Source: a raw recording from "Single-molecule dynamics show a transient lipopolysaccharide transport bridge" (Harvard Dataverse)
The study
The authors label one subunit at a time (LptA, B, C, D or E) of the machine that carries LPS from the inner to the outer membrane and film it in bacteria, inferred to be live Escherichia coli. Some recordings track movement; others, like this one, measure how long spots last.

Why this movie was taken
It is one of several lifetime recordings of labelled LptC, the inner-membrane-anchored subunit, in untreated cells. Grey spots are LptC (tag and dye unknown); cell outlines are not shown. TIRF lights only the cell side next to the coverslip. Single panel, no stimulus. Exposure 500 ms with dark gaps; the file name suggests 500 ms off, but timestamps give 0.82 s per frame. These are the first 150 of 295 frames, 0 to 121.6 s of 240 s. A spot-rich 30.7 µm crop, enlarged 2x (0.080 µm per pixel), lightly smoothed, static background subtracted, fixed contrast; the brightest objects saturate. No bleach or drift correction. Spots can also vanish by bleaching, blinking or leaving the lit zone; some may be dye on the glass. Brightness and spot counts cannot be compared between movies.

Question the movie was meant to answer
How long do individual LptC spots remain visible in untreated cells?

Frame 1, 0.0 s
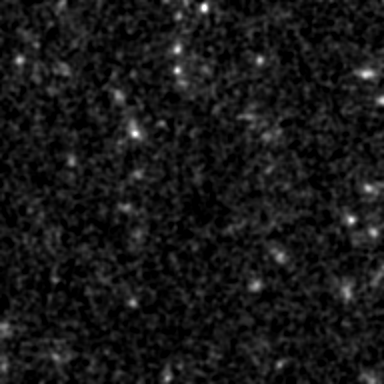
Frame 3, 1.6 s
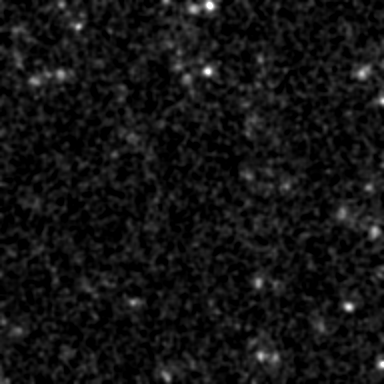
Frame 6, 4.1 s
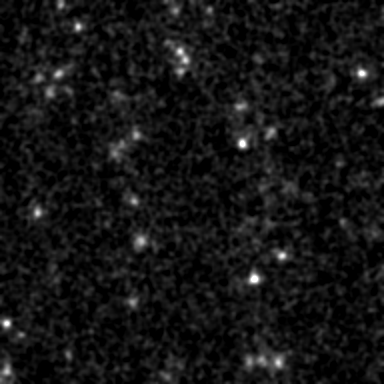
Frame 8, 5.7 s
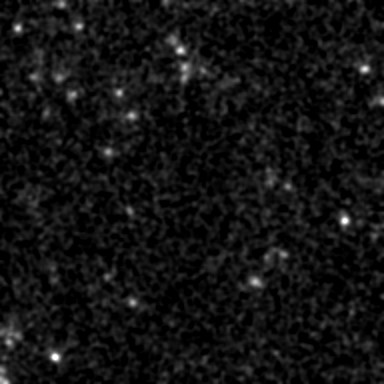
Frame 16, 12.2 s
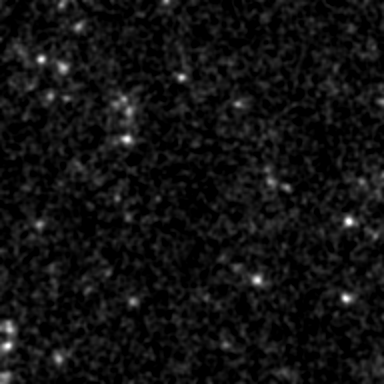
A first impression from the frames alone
Two preferred LptC sites about a cell length apart, one reused for the whole movie. The contact sheets show LptC returning to one place below and right of centre at 0.0-6.5, 9.8-17.1, 31.0, 37.5-41.6, 55.5, 65.3, 84.1, 106.9 and 111.0-121.6 s, mostly within about 0.5 µm by eye. A second place, roughly 3 µm away, is lit at 0.0, 4.1-6.5, 23.7, 27.7 and 43.3 s, with little bright signal between them in most of these frames. The notes treat these as separate events, yet this recurrence lasts longer than the highlighted right-of-centre site. The spacing is about one cell length, so a guess is that LptC docks mainly near the two ends of one cell. In other work old outer-membrane protein is known to collect toward poles, so LptDE docking sites could be polar. Two small cells, or one long-lived blinking dye, remain possible.

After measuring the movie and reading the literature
One often-lit LptC zone, probably not two poles
A patch in one rod-shaped bacterium does light up with LptC for the whole two minutes, but so do patches in 38 of 43 rods measured, and the second patch 3 µm away most likely lies in a separate, differently angled bacterium.

The test that would settle this, a cell outline on this movie, cannot be run. What can be measured speaks against two docking sites at the ends of one cell.

Site A is real. It holds 74 localisations where 2 are expected off cells, in every fifth of the movie. But that is ordinary: the busiest micrometre is lit in every fifth in 38 of 43 rods across five movies, and this rod ranks eighth for frames lit. Labelled LptC moving in a lit membrane gives such recurrence.

The pairing with B fails. Rod A is about 4 µm long and runs away from B, which has its own axis. The gap is near empty: 3 localisations against 3.3 expected, or 5 against 1.4 on the stricter background, no more than in strips beside it. No rod among 43 has so empty a middle, though rods were chosen as continuous shapes, which favours that result. With independent phase outlines in one other movie, 0 of 6 well-lit cells have two lit ends and a dark middle. Against my reading, 4 of 10 outlined cells are nearly dark throughout, so an unseen cell in the gap is possible. Two cells remain about 88% likely.

A is not a stuck dye: its spots move 15-20 times more, by squared displacement, than spots stuck on the glass.

The rod is uneven, 65% of detections falling in one micrometre. I first read this as longer stays in one half, but that contrast is strong under one linking rule and absent under wider ones (p 0.0008 to 0.29). It was also the most extreme of 43 rods, and other one-sided cells exist in other movies. Spots at A are brighter at low threshold, and 23 of 40 lower-rod detections fall in frames 31-75, so tilt in the thin lit layer, or two daughters, could contribute. The cause is untested.

Could processing make it? Projection flattens the membrane and averaging hides which cell a spot is in; sampling stills made two neighbours look paired. Smoothing and background subtraction do not create the recurrence. The crop is half the recording.

Closest opened work, PMC11898776, finds new LPS along the side wall and at division sites, never at old poles. Random LptD islands agree. Polar pull through a bridge is known for TolA with colicin. The source paper could not be opened. Nothing new is established.

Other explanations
(1) Two polar sites of one cell, about 4%: against, axes and gap, 0 of 6 outlined lit cells show it, and end tenths hold 61 of 671, 218 of 1421, 164 of 1137 and 25 of 245 localisations, below the 20% of an even spread (fluorescence outlines under-measure ends). For: other3 has a mixed profile and some single cells favour an end.
(2) A, B in touching daughters or an unseen dark cell between, about 8%: not excluded without outlines.
(3) One stuck blinking dye at A, about 2%: against, motion 15-20 times stuck spots. A mobile blinking dye inside the cell is not excluded.
For A's one-sidedness only: (4) TIRF tilt or rocking, about 20%: 23 of 40 lower-rod localisations (beyond 2.5 µm) fall in frames 31-75, and upper spots are brighter at low threshold (79 vs 64; 90 vs 50-73 by zone), though equal at stricter ones (92 vs 94; 102 vs 102). (5) A real zone of longer docking, about 8%: linker-dependent, see below. (6) Two daughters with different label, about 12%: dip near 2.2 µm.

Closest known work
Nearest opened: PMC11898776 (passages): same transport system in live E. coli; new LPS appears along the cylinder and at the division site, never at old poles; it follows the product, not LptC, and argues against polar docking. PMC11912417 (opened): LptD islands randomly distributed; old OmpF strongly polar, old LPS mildly; not LptC. PMC5852019 (opened): a colicin bridge confines TolA and pushes it to the poles; names LPS secretion as a possible further case; other proteins. PMC9242858 (not opened, abstract): old outer-membrane proteins go to the poles. PMC10842706: same recordings, could not be opened. Left as new: nothing established; only an untested one-rod unevenness.

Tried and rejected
Two poles of one cell. Stuck dye and drift. Longer durations in A's half: my first result (4.1 vs 1.6 frames, p 0.0002 one-sided; 1 of 43 rods at p<0.01, 5 of 43 at p<0.05 where about 2 are expected) did not survive other linking rules: two-sided p 0.084 (4 px, gap 1), 0.039 (6 px, gap 1), 0.0008 (6 px, gap 2), 0.23 (9 px) and 0.29 (12 px). Earlier statement that no rod elsewhere is as one-sided: withdrawn. One other-movie rod has a 2.7-fold duration ratio (7.22 vs 2.65), another holds 81% of localisations in 1 µm, and one outlined cell has 38, 21 and 1 localisations from end to end. Slower motion at A: not shown (0.077 vs 0.100 µm2 per frame, only 5 lower steps). Relative per-frame threshold dropped because counts rose as noise fell.

